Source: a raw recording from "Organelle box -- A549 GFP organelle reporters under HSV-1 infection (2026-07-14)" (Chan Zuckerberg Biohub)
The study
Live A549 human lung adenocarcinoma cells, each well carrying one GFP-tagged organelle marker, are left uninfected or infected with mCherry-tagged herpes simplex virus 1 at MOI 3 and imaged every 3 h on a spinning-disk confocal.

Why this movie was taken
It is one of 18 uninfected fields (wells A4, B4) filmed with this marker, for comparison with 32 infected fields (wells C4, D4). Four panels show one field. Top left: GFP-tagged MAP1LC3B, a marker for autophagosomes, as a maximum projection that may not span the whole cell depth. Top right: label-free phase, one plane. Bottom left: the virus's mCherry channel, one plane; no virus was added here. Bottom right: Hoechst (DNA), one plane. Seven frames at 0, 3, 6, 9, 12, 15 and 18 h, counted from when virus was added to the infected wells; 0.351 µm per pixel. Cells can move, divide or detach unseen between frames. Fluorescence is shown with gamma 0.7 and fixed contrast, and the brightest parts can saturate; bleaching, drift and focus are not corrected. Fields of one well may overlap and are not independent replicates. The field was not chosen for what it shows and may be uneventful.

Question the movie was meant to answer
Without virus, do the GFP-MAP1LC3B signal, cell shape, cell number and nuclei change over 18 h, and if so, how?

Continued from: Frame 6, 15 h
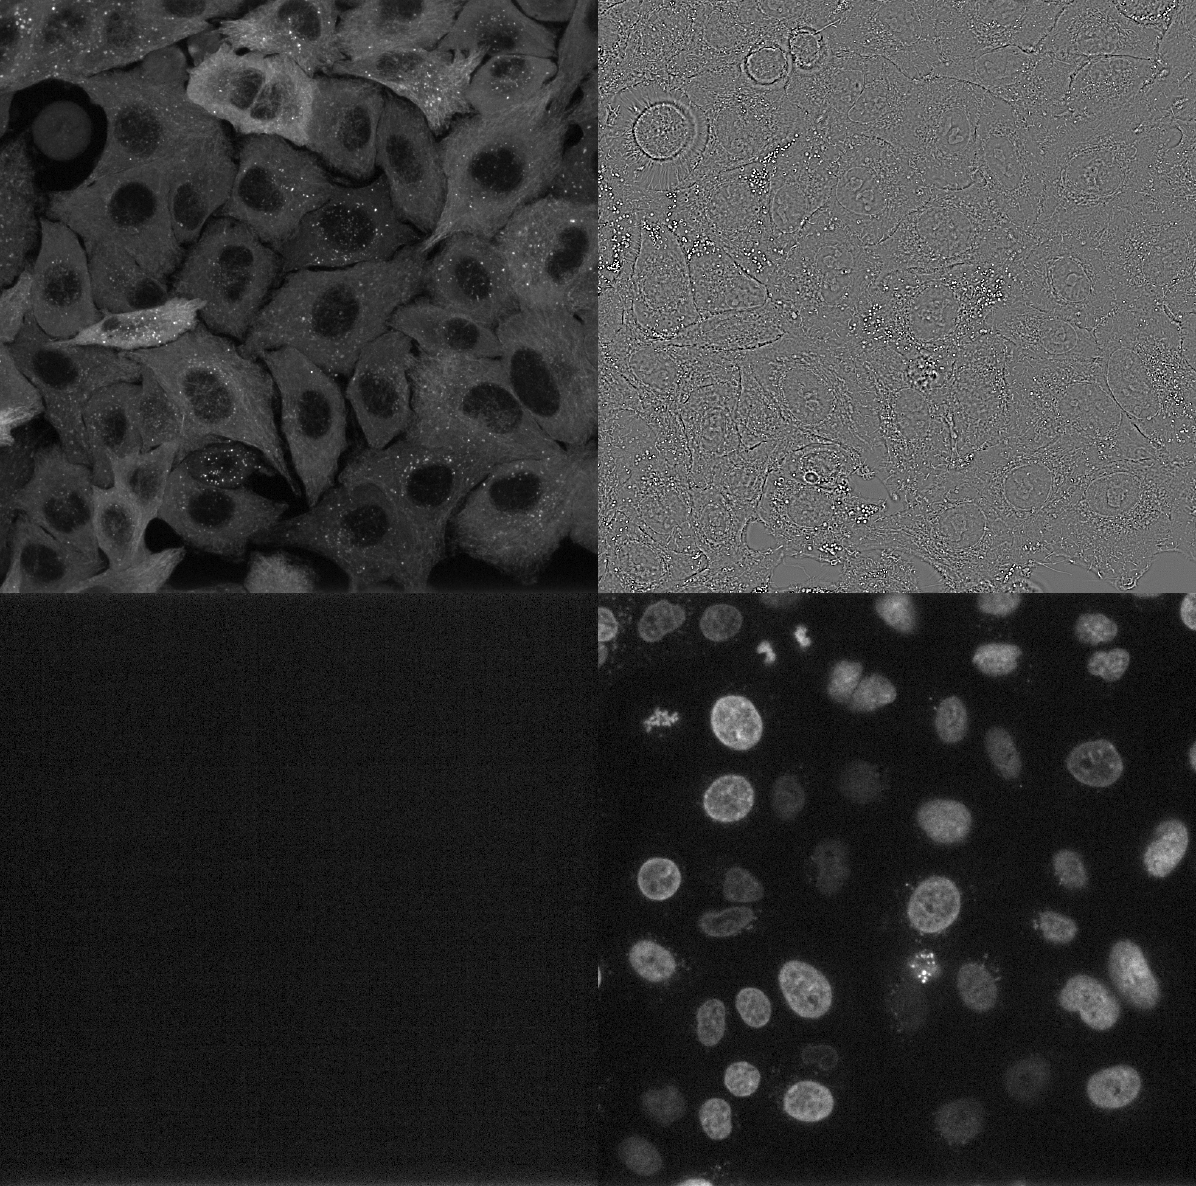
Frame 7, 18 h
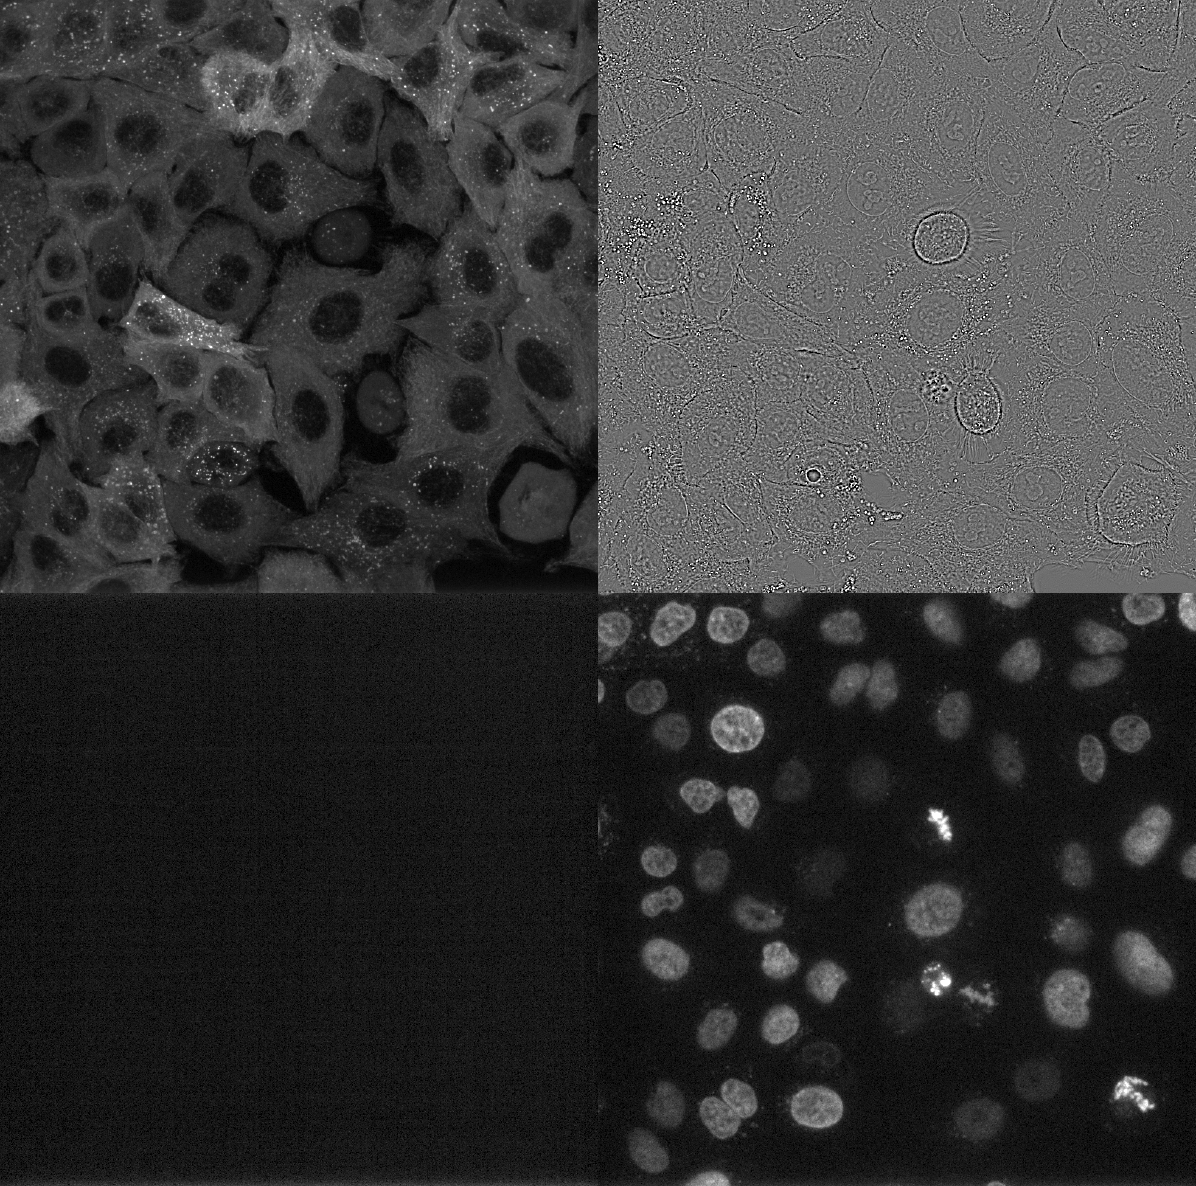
Uninfected cells are still cycling. The upper-left mitotic cell has become two smaller, respread cells, and the nearby telophase chromatin bars have given way to interphase nuclei. At least four other nuclei, three on the left and one at the upper right, have each been replaced by a smaller pair, so those cells probably divided unseen. The upper-right one was the large cell whose puncta rose and fell earlier. A border now separates the LC3B-bright upper cell's paired nuclei, so they are most likely two daughters rather than a binucleate cell.

Three more cells have entered mitosis: the central puncta-rich cell carries a metaphase-like chromatin plate, while a debris-flanking cell and a lower-right cell look prometaphase. All three have rounded up, and their LC3B is diffuse with few or no puncta. The central and lower-right cells had puncta at 15 h, which fits reduced formation with continued clearance, though rounding also changes the depth sampled. The debris-flanking cell had been losing puncta well before it rounded.

Interphase cells along the upper edge and at the lower left have gained puncta, raising puncta per cell area by about 30% since 15 h, perhaps because crowding or nutrient depletion raises autophagy; slower clearance is equally possible. Debris persists. With mCherry still at background, the baseline is proliferation and crowding with uneven LC3B puncta that become scarce in mitosis.

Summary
A549 cells make autophagosomes by attaching soluble LC3B to forming membranes, then clear them in lysosomes. GFP-MAP1LC3B puncta therefore show the balance of formation and clearance, not flux. Here that balance shifted within hours and differed between neighbours while the population grew.

At 0 h the cells were subconfluent, with mostly diffuse LC3B and scattered puncta, and one probable sister pair was in late mitosis. That pair respread and regained puncta by 3 h. The small round cell that at first looked stressed flattened by 6 h as its nucleus enlarged, carried brighter puncta by 12–15 h, and most likely is the cell in metaphase at 18 h. Cells divided throughout, most visibly from 12 h, and nearly filled the field by 18 h. Mitotic cells rounded up and had few or no puncta. A large right-hand cell gained puncta by 9 h and lost most of them by 12 h, hours before it divided, so mitosis itself explains only part of the variation. No cell clearly died.

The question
The movie answers largely for this field. Cell number rose: nuclei in view went from about 38 to about 58 (0 and 18 h, approximate), supported by mitoses at 0, 12, 15 and 18 h, although migration across the edges also contributes. Cover rose from about half to over 90% of the field. Cells first spread into the gaps, so area per nucleus grew until 9–12 h, then shrank as divisions accumulated. Most interphase nuclei stayed smooth, with smaller pairs after division and some notched ones. Diffuse LC3B per cell area barely changed. Puncta per cell area roughly halved by 6–9 h, partly by dilution as cells spread, and rose by about 30% between 15 and 18 h. A second field of this well and one of the other control well also declined early; the late rise appeared only in this well. Flux cannot be judged. mCherry stayed at background throughout, so these changes occur without detectable virus.

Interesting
1. Puncta are scarce in mitosis. The prometaphase right-hand cell lost its puncta between 9 and 12 h, and the central and lower-right cells between 15 and 18 h; a debris-flanking cell lost most of its own before rounding. Published work disagrees on why: autophagosome synthesis is repressed by CDK1 (PMC7138195), or puncta fall while flux stays active (PMC5129964). I am fairly confident of the association, less of the cause, because rounding changes the depth sampled. Full-depth imaging every few minutes with an early omegasome marker would test it.

2. The small LC3B-bright left cell looked contracted at 6 h, had spread processes and a crescent-shaped nucleus by 9 h and was puncta-rich at 18 h. It may have recovered from stress or escaped from between, or inside, neighbours; internalised cells can escape alive in other lines (PMC10907354). Survival is fairly likely if tracking is right; the cause is a guess. Membrane labelling, caspase reporters and frequent z-stacks would help.

3. Diffuse LC3B looks fibrous in several spread cells, such as those at the upper and right edges at 6–9 h. LC3 is known to bind microtubules (PMC2843706), but I am only moderately sure of the texture. Tubulin co-labelling, nocodazole and a lipidation-deficient G120A mutant would test it.

